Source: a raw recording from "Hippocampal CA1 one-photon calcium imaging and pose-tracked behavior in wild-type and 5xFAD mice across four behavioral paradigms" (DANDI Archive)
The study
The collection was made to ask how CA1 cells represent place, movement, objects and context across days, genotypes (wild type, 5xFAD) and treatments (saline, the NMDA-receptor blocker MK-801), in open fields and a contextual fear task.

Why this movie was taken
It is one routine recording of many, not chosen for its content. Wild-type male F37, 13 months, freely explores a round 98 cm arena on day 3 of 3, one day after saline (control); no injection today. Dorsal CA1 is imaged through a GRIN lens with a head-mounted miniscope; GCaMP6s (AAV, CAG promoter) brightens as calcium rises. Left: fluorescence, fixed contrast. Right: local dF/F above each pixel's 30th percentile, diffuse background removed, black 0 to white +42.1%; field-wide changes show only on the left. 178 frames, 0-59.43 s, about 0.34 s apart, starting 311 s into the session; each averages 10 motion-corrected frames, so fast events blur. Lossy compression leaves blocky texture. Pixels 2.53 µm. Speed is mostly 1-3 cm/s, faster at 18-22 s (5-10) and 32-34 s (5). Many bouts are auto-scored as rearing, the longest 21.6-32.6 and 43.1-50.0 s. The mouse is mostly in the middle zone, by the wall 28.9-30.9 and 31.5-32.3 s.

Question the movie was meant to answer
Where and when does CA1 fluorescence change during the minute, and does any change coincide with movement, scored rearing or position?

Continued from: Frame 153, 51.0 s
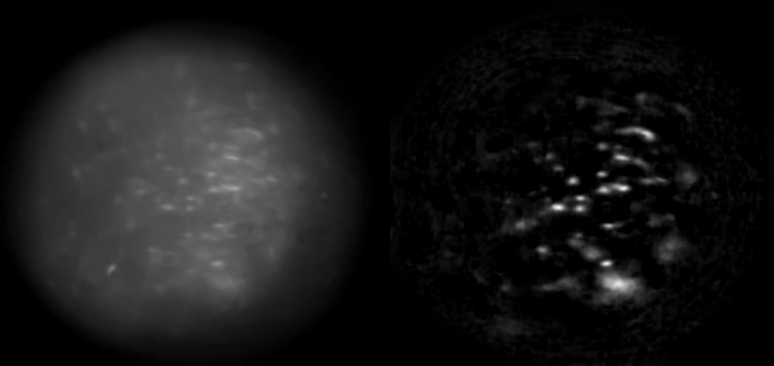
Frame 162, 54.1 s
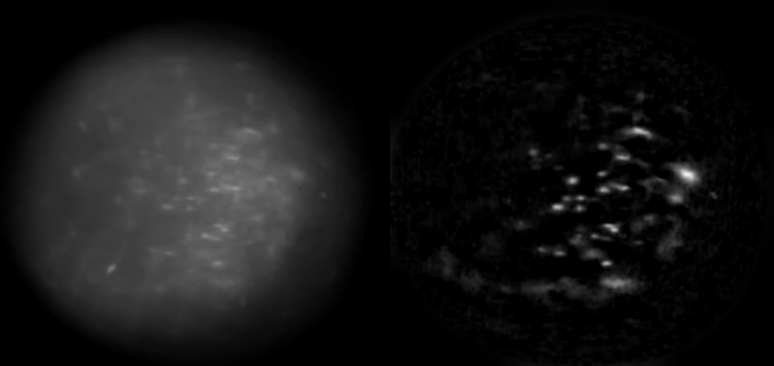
CA1's main local activity moves from the lower diffuse patch to a separate site near the lens edge. The lower patch stays bright until about 51.7 s, then loses calcium in place, so the suspected early microwave has not developed. Near the lens edge, a faint haze strengthens slightly by 52.4 s and surges by 53.1 s into a compact source, in raw fluorescence too; a smaller neighbour follows by 53.7 s. The source is broader than one typical soma, so nearby cells firing together, an out-of-focus neuron or an astrocyte could supply it. Dimmer tissue separates the two sites and no front crosses it.

Between them, two adjacent soma-sized sources brighten from 52.4 s and persist, probably through bursting, while the trio from 50.0 s slowly fades. A long, faint band also develops from 53.1 s beyond the lower patch; its thin contour suggests motion, focus or a vessel edge as readily as neuropil. A scored rear covers nearly the whole interval (from 50.8 s). One site fades and the other surges within it, more than 2 s after it began, so the rear gives no simple timing cue for either.

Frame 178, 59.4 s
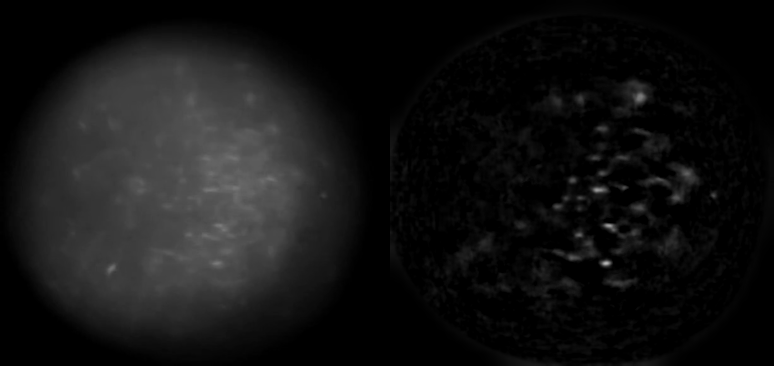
CA1 ends the minute quieting: the lens-edge source, just past its peak, loses calcium steadily throughout, dimming in raw fluorescence too, and breaks into a faint curved remnant. An elongated source on its inner side brightens by 55.7 s and outlasts the peak, perhaps neighbouring cells or processes, but no front travels inward. The lower diffuse patch and its long band also fade, and raw fluorescence over the whole field drifts to its lowest level of the minute.

Single cells still take turns. One soma on the patch's far side switches on by 55.1 s and fades by 57.8 s, while another just above the lower patch strengthens from 56.7 s and stays up, and a third brightens nearer the centre by 58.4 s. Near the upper edge, a compact source with a haze appears by 56.7 s and persists, probably a bursting or out-of-focus cell.

A scored rear ends at 54.9 s; no run or wall visit falls here, and the lens-edge decline had begun before the rear ended. Across the minute, local changes were mostly asynchronous and their overlaps with behaviour single coincidences, while a diffuse field-wide signal loosely followed speed. Neither place coding nor microwaves were established.

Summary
CA1 pyramidal cells turn CA3 and entorhinal input into bursts of spikes, and GCaMP6s reports the resulting calcium with slow decay. Over this minute the field showed three kinds of change. Soma-sized sources switched on and off on their own schedules throughout, as asynchronous firing would. Larger, slower events rose locally. A saturated cluster present at 0 s drained in place for over 10 s, resolving into separate somata. A smooth source rose from 9.4 s, peaked near 12.4-12.8 s and faded without spreading. A second one beside it appeared at about 18 s, surged and plateaued; from about 21.1 s tissue on its lens-edge side gained calcium, and from 21.8 s the first lobe lost it. The newer lobe dominated by 24.5 s, held until about 26.2 s and had largely decayed by about 31 s. Smaller, staggered recruitments followed at 33-40, 44-45 and 49-51 s, and a compact source flared near the lens edge at 53.1 s. Third, raw fluorescence across the whole field fell until about 14 s, rose by about 18% to a plateau at 21-24 s, fell back by 26.5 s, and rose again by about 9% at 29-35 s. Whether neurons, neuropil or astrocytes supplied the smooth and field-wide signals is unresolved.

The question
Where and when is clear: large local events at 0-11, 9-17, 18-31 and 50-55 s, mainly in the initial cluster, the lower tissue and near the lens edge, with single cells changing throughout. The best match to behaviour is the field-wide signal, which loosely followed speed averaged over the current and previous 2 s (r = 0.66; 0.70-0.94 in three other mice that ran). It began to rise just before the 18-22 s run, was already up before the 32-34 s run, and in this mouse's clip from the day before it also rose while the mouse barely moved, so speed is not its only cause. For scored rearing there was no link: 61% of local onsets fell within rears, which fill 61% of the minute. The 9.4 and 18 s events appeared before the rears that overlap them, and the handover began before the long rear of 21.6 s. The mouse changed zones several times within that 11 s bout, so the automatic score may not be a single true rear. Cells brightened around the wall visit (29.5-31.2 s), but place tuning needs repeated visits.

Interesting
1. Calcium activity advanced over about 100 µm between 20 and 24.5 s, at very roughly 20-35 µm/s, then stopped or left the field of view. Reported CA1 microwaves are 200-300 µm across and move at 5-25 µm/s with plateau-like activity (PMC11265795), so a small or abortive one is plausible, as is sequential recruitment of neighbouring groups. I am confident of the handover, not of the mechanism. Full-rate data and comparison with lower viral expression would test this.

2. This mouse's clip from the day before also opens on a saturated local patch, at a different site, that drains over 10 s or more while the mouse is nearly still. Patches exceeded 150 µm in both clips, but stayed under about 80 µm at the same threshold in three other mice. Large slow events may therefore recur in this animal, independent of running; local over-expression or abnormal excitability are guesses. I am moderately sure they are unusual. Simultaneous electrical recording would test for epileptiform firing, and histology for expression level.

3. The field-wide rise left in-focus cell contrast unchanged, which favours added diffuse signal over a lamp or focus change. Neuropil and out-of-focus calcium are likely, but blood volume also changes apparent fluorescence at locomotion onset, by about 1% in two-photon imaging of cortex (PMC12119086). A calcium-independent fluorophore in the same cells would separate them.

4. The smooth sources at 11.1 and 19.5 s show no separate somata and last many seconds. They could be astrocytes, neuropil or out-of-focus neurons; my confidence in any one is low. Neuron-restricted GCaMP, a separate astrocyte reporter or two-photon imaging would separate them.

